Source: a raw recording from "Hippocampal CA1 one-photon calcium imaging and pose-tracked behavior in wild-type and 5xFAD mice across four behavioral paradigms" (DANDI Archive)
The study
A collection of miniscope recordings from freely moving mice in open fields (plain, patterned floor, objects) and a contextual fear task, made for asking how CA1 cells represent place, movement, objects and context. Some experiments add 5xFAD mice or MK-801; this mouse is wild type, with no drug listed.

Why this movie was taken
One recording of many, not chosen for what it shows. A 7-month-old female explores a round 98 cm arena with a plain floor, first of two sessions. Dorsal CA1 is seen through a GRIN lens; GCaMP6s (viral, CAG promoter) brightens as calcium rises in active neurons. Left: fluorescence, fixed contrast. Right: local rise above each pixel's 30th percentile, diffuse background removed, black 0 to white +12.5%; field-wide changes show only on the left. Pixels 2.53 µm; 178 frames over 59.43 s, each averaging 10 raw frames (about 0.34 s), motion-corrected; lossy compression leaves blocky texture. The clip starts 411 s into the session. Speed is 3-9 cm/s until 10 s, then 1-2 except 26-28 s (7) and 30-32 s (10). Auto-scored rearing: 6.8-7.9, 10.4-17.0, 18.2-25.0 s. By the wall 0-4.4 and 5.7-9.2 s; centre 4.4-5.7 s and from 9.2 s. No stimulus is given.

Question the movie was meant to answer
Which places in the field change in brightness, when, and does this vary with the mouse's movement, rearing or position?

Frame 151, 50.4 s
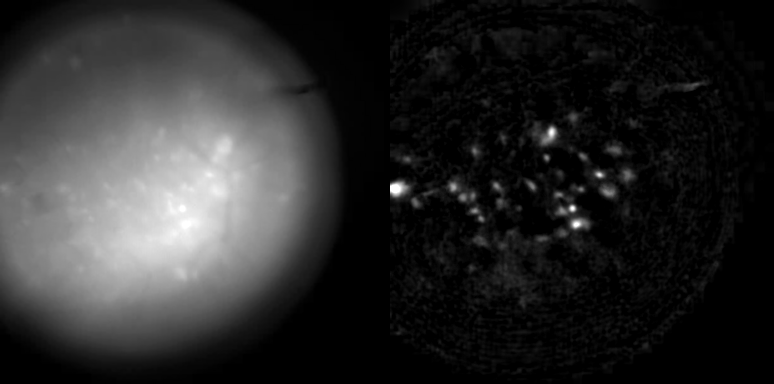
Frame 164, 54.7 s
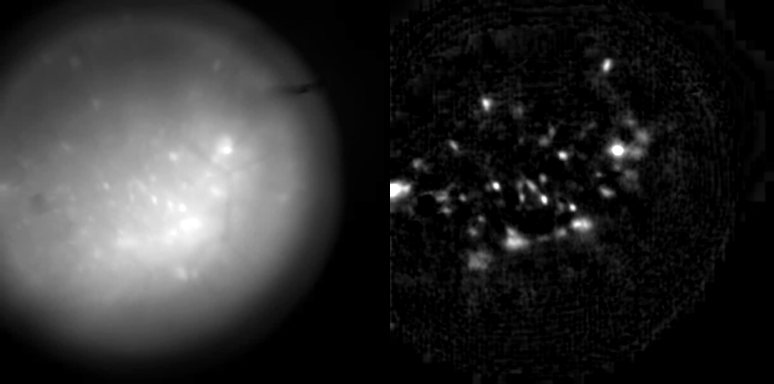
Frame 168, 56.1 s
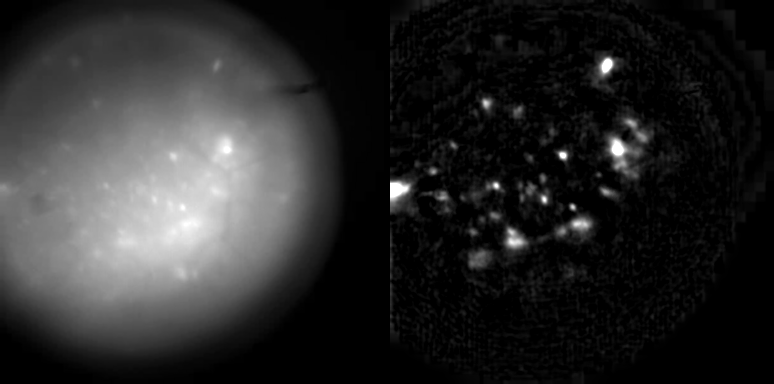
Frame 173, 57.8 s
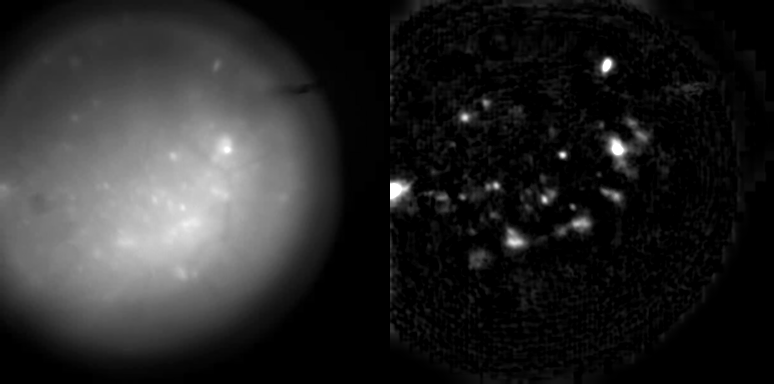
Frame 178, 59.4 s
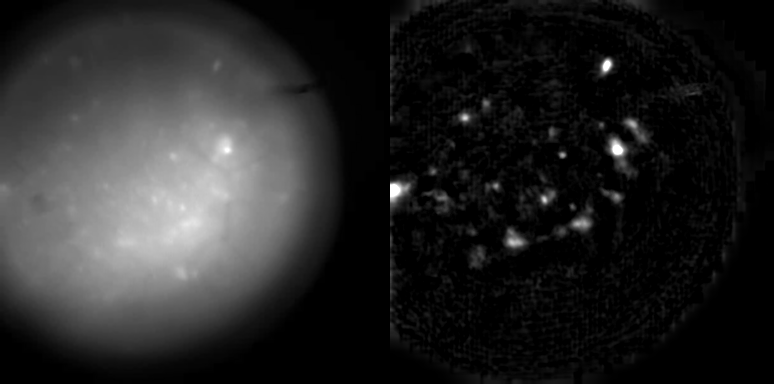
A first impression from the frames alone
Scattered cells step up almost together during stillness, then follow different courses. Frames: between 54.1 and 54.7 s many separate sites brighten, with the notes' count of 10 of 115 tracked sites stepping in one 0.34 s interval, while tissue moves less than 1 µm. Afterwards the high cell keeps climbing and the upper-left cell decays. Known: ripple-associated reactivation occurs in pauses. Inference: a shared trigger with different subsequent firing would fit, for example a ripple or an input change that starts longer firing in some cells.

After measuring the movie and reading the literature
Loose burst of brain cells in near-stillness
While one mouse was nearly stationary, 12 of 214 scattered bright spots in its hippocampus stepped up in one third of a second, within a burst spread over about a second, then faded at different rates while one cell kept climbing for about two seconds; the cause is untested and chance grouping is not ruled out.

First, what could not be tested: there is no LFP, no behaviour video and no unaveraged or full-session trace here, so ripple, posture and true synchrony remain open.

Seen: 12 of 214 sites in the raw fluorescence step up into frame 164 (54.7 s), against a shuffle 99th percentile of 10. They are compact and scattered. Image processing did not make them: they are in the left panel, not only in the background-subtracted right panel; a simulated 0.3 px shift gives at most 0.12% against rises of 1.4-19.6%; one of 194 off-site positions steps at that frame; and larger field-wide rises bring one or two steps each. Averaging 10 raw frames can, however, make onsets up to 0.34 s apart look simultaneous, and choosing a one-minute excerpt limits the null.

"Almost together" is weakened. Onsets number 4, 5, 6 and 3 in frames 162-165, with 5 more at 167; the upper-left cell began at 160. Single-frame onset coincidence is within shuffle at all four thresholds. A three-frame window gives p 0.012-0.044 in the slow period but 0.09-0.33 in the whole clip, where movement at 3-5 s brings bursts as large.

"Then follow different courses" holds for this event: one cell, quiet for 54 s, climbs for seven frames to 34%, while others peak and decay. Similar climbs occur in 7 of 194 sites and in three other movies.

Cause: untested. Step counts tend to be higher one frame after tissue motion. After 20 s the coefficient is positive in six of six movies but small (0.09-0.29), and in this clip it is significant by one estimator and not by the other. The jolt into frame 163 is the largest of 177 by phase correlation but 15th by least squares; a comparable jolt at frame 116 has no burst; an edge proxy fails in five of five other movies. So a state-linked burst is my leading reading at 45%, with chance at 30% and a ripple at 15%.

One of five other movies has a burst above shuffle at several thresholds, though not at the loosest.

Nearest known: PMC6435325 reports synchronous CA1 calcium events in freely behaving mice, 12.6% coinciding with ripples, and event bursts mostly with movement. PMC13400744 shows state transitions recruiting some place cells in immobility. What is left is one ordinary instance, with a slow-climbing member. The dandiset record does not mention it, and no source paper was found.

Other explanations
1) Chance clustering of independent transients, about 30%. For: single-frame onsets within shuffle; 3-frame whole-clip p 0.09-0.33; event chosen after looking. Against: slow-period 3-frame p 0.012-0.044; raw steps in a check exceed the 99th percentile.

2) Ripple or reactivation, about 15%. For: low speed, scattered cells, published partial overlap of synchronous calcium events with ripples. Against: onsets over about 1.3 s, some earlier; equal bursts during movement. Untested, no LFP.

3) Motion or focus artefact, under 3%. A simulated 0.3 px shift gives at most 0.12% against 1.4-19.6% observed; off-site 1 of 194; rises persist for seconds. Sharpness changes little.

4) Shared neuropil or gain step, under 3% for the bright members. Rises of 2.3-4.3% at frames 77-80 bring 1-2 steps each; count versus field change r -0.06. Weak members such as (134,193), 1.7%, are less secure.

5) Place or head-direction firing in a nearly stationary mouse: within the leading class; not separable without pose data. The remaining few per cent is unassigned.

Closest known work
NEAREST: PMC6435325 (opened, passages). Same: endoscopic GCaMP6 of CA1 in freely behaving mice, synchronous multi-cell events above shuffle. Differs: at least 5 cells within 250 ms, LFP recorded; 12.6% of synchronous events coincided with ripples, and most event bursts were movement-associated. Left as new: only this single instance with its slow-climbing member; no new principle.

PMC9640218 (opened, passages): head-fixed two-photon with surface electrodes; 35% of synchronous calcium events coincide with ripples.

PMC12517686 (opened, passages): voltage imaging; 25 ms ensembles in movement and immobility, outside contralateral ripples. Far finer time scale.

PMC13400744 (opened, passages): head-fixed immobility; some place cells fire more at whisker-pad-marked state transitions. Closest to the favoured cause, with state measured by them and not here.

PMC12483510 (opened, passages): large prolonged transients in CA1 cells, which it treats as possible complex spike bursts; a lead for the climbing cell, not a match. Malvache et al. 2016 known only as cited; not opened.

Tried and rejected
Motion artefact: simulated shift too small. Neuropil step: larger field rises without steps. Same group co-active earlier: at most 4 of 7 members in 3 frames, at frames 40-42 during scored rearing, equal to the 95th percentile of random sets; prior pair correlation 0.17, inside the null (95th percentile 0.22). "Largest jolt of the clip" as a trigger: withdrawn, because a second estimator ranks it 15 of 177. The correction offset does change at 162-163 and hold (copied edge columns), but a similar change at frames 109-116 and others make this only suggestive. Edge-displacement coupling: script failed in the second movie; repeated, significant only over the whole of this clip. Climbing as unusual: runs of 6 or more rising frames in 7 of 194 sites here and in 3 of 5 other movies. Sequence during earlier walking, unaveraged timing, full session: not testable here.

